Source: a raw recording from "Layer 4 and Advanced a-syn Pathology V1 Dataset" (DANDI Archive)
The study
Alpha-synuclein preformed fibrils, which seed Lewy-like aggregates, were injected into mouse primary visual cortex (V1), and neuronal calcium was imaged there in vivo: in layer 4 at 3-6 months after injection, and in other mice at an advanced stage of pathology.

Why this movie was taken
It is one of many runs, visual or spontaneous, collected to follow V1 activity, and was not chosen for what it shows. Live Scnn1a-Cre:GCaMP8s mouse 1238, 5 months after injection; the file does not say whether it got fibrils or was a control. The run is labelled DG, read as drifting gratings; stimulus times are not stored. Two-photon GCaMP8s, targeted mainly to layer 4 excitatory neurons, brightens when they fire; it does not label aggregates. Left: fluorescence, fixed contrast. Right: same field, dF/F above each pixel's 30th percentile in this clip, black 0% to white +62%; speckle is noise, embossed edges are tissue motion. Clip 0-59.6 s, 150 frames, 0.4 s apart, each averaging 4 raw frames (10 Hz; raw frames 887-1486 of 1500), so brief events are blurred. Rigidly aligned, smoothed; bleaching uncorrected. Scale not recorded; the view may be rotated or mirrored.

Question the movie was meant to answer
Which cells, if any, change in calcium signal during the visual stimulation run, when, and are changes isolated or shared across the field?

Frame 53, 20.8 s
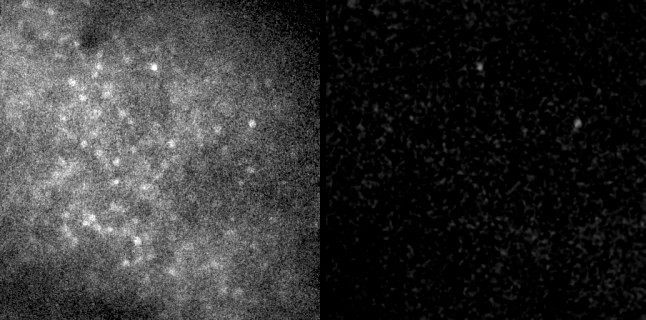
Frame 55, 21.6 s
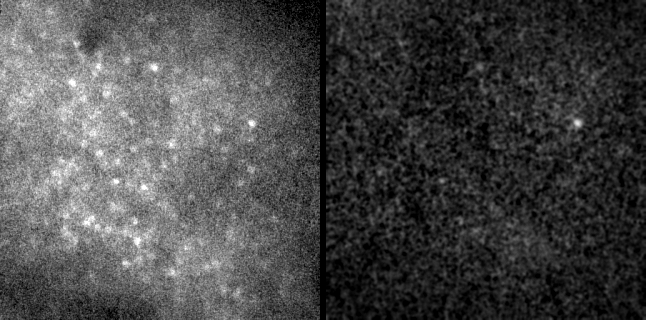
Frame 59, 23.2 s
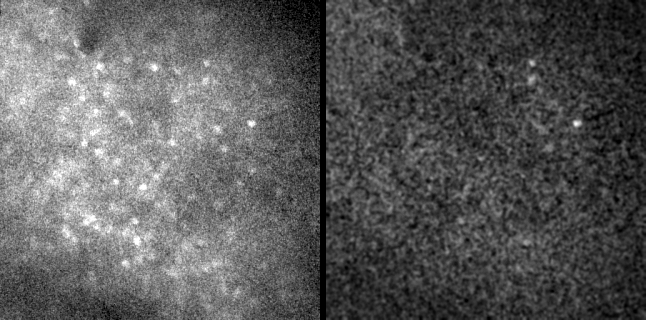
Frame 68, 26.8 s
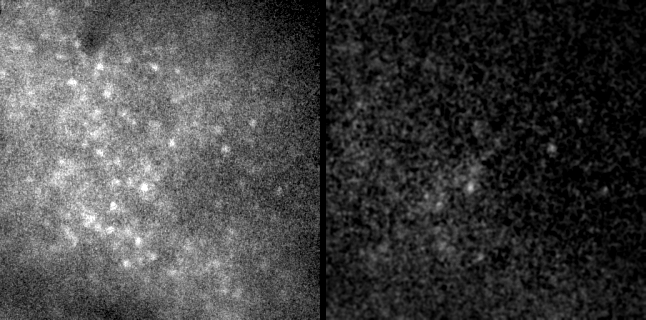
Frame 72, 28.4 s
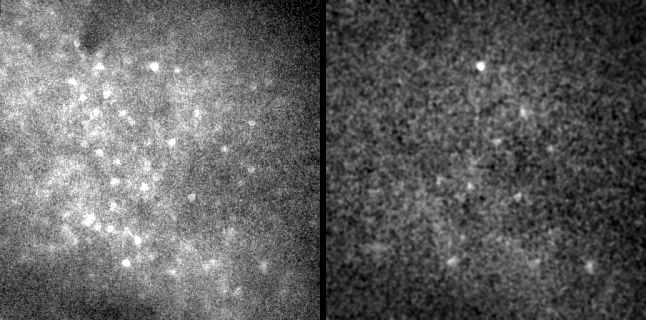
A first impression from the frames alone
Apparently separate central events probably belong to one recurrently active neuron. Frames: a compact dF/F source appears at nearly the same place relative to other cells at 20.4, 25.2, 28.4, 40.8, 44.0-46.0 and 48.4 s. The offset between appearances looks smaller than one soma. The notes count several of these as different cells, so turnover was overstated and this neuron recurs about as often as the upper soma. Inference: strong drive, broad tuning or high excitability could produce this. Repeated return to focus is less likely to explain it alone, because the cell brightens while its surround dims around 44.8 s.

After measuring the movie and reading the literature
Most central flashes come from one neuron
Most brightenings just right of centre that looked like several cells come from one nerve cell active in bouts of seconds, but one of them, near 25 seconds, sits slightly off and may include a second source.

Do several brightenings near the field centre belong to one neuron? First, what speaks against it. The appearance at 25.2 s does not sit cleanly on the cell: averaged over 23.6-25.6 s its source is 2.6 px low, and the misfit exceeds all 40 control injections. A second soma or process, or uncorrected local distortion, may contribute there. Deconvolution and footprint separation on all raw frames, and alignment to stimulus times, could not be done.

The rest holds. A soma at x 172, y 143, visible at rest and among the ten most contrasty of 253, rises 14-27% above baseline after neuropil subtraction at 8 of 8 named frames. Two of three bouts, and the last part of the remaining one, localise to it within 0.6 px when averaged. A soma about 24 px away, active at 56-57.6 s, separates by the same measurement. So turnover in the notes was partly overstated, though turnover between cells also exists.

The first reader's list of appearances needs condensing. They are samples of fewer, longer periods: a step at 20.4 s, then 23.6-29.2, 40.0-42.0 and 43.2-48.8 s. Viewing selected stills, and frame-wide brightness changes in the dF/F panel, make bouts look like separate flashes. Averaging four raw frames blurs firing inside each bout and hides brief events; the 60 s excerpt and 30th-percentile baseline limit counts and amplitudes. None of these would create a soma-shaped signal at one place.

Focus is unlikely: the soma follows neither focus nor lateral motion, and its neighbours do not rise with it. However, field-wide modes carry 45% of its variance, and removing them halves the difference between active and quiet periods. At 44.8 s the cell brightens while its surround dims, as reported.

The upper soma comparison is fair in rank: 62 and 43 frames above threshold, first and second of 215. The central cell is one of 7 of 215 somata here with a run of 6 s or more and one of 3 with three runs of at least 2.4 s. That makes it unusual in this clip, but the other five movies have 16 of 213 to 137 of 267 somata with such long runs. In the spontaneous run of the same field the cell is less active, one cell in two clips.

Cause is untested. Stimulus times and injection group are absent. Responsive layer 4 cells are ordinary (PMC7092962); fibril-linked hyperactivity is reported in another area (PMC8643497), and nothing here tests it. No source paper was found. What remains is a useful correction to the notes about one cell, with no new biology.

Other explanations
1. A second soma or process about 2-3 px below contributes at 23.6-25.6 s: about 30-35%. For: a check as above; diffuse displaced fits; weaker co-variation of soma halves in f56-69 and a low spur in the first-bout map. Against: correlation-map centroids for f56-69 and f95-128 fall at y 142.8 and 142.6, and the 2.6 px offset is under one soma diameter. For the 40-49 s bouts this rival is about 5%.
2. Local tissue distortion, or a bright-frame background, not captured by the motion terms, producing the 23.6-25.6 s offset: about 10%. For: the whole field is brighter then (global 1.08-1.10), and absolute fits show soma and near cells moving alike (0.56,-0.62 against 0.29,-0.39). Against: two motion-corrected fits left or enlarged the offset.
3. Focus change accounting for the bouts: about 5%. Against: correlation with field focus index 0.08 and lateral shift 0.12/-0.15; none of 20 somata within 50 px correlates above 0.07; contrast rises 59% while the median soma changes 1%, and only 1 other of 147 rises as much. For: five field-wide modes explain 45% of its variance, and the on-off difference falls from 1.66 to 0.82 SD after removing them.
4. Neuropil or frame-wide flicker: under 3%. It inflates the dF/F panel at f64 and f72 (ring 0.17, 0.21) but the bouts survive subtraction.
5. Synuclein-related hyperexcitability: under 5%, untestable here.

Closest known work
Nearest opened: PMC7092962 (passages), drifting gratings in mouse V1; about 90% of layer 4 cells respond, preferred dF/F about 29%. Same: modest responses in layer 4 cells. Differs: stimulus-locked, many trials. Nothing is left as new beyond bookkeeping for one cell in one clip.
PMC8643497 (opened, passages): GCaMP6s in somatosensory cortex after striatal fibrils; raised whisking-associated activity. Differs: area, indicator, control groups.
PMC10060165 (opened, passages): jGCaMP8 kinetics.
PMC6971207 and PMC11291145: search openings only, not opened.

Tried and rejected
Residual block registration did not sharpen the mean (27.4 to 27.2), so motion was modelled instead.
My earlier reading that shared tissue motion explains about half the 25.2 s offset was dropped: it rests on a check, and checks speak against it.
Single-frame localisation and free two-source scans: injected controls showed poor power.
A 20 s stimulus cycle: autocorrelation 0.30 in the cell, -0.02 in the 40 most active somata; rejected.
Threshold event counts: inverted traces gave many false events.
Deconvolution of 1500 raw frames: not possible with this clip.

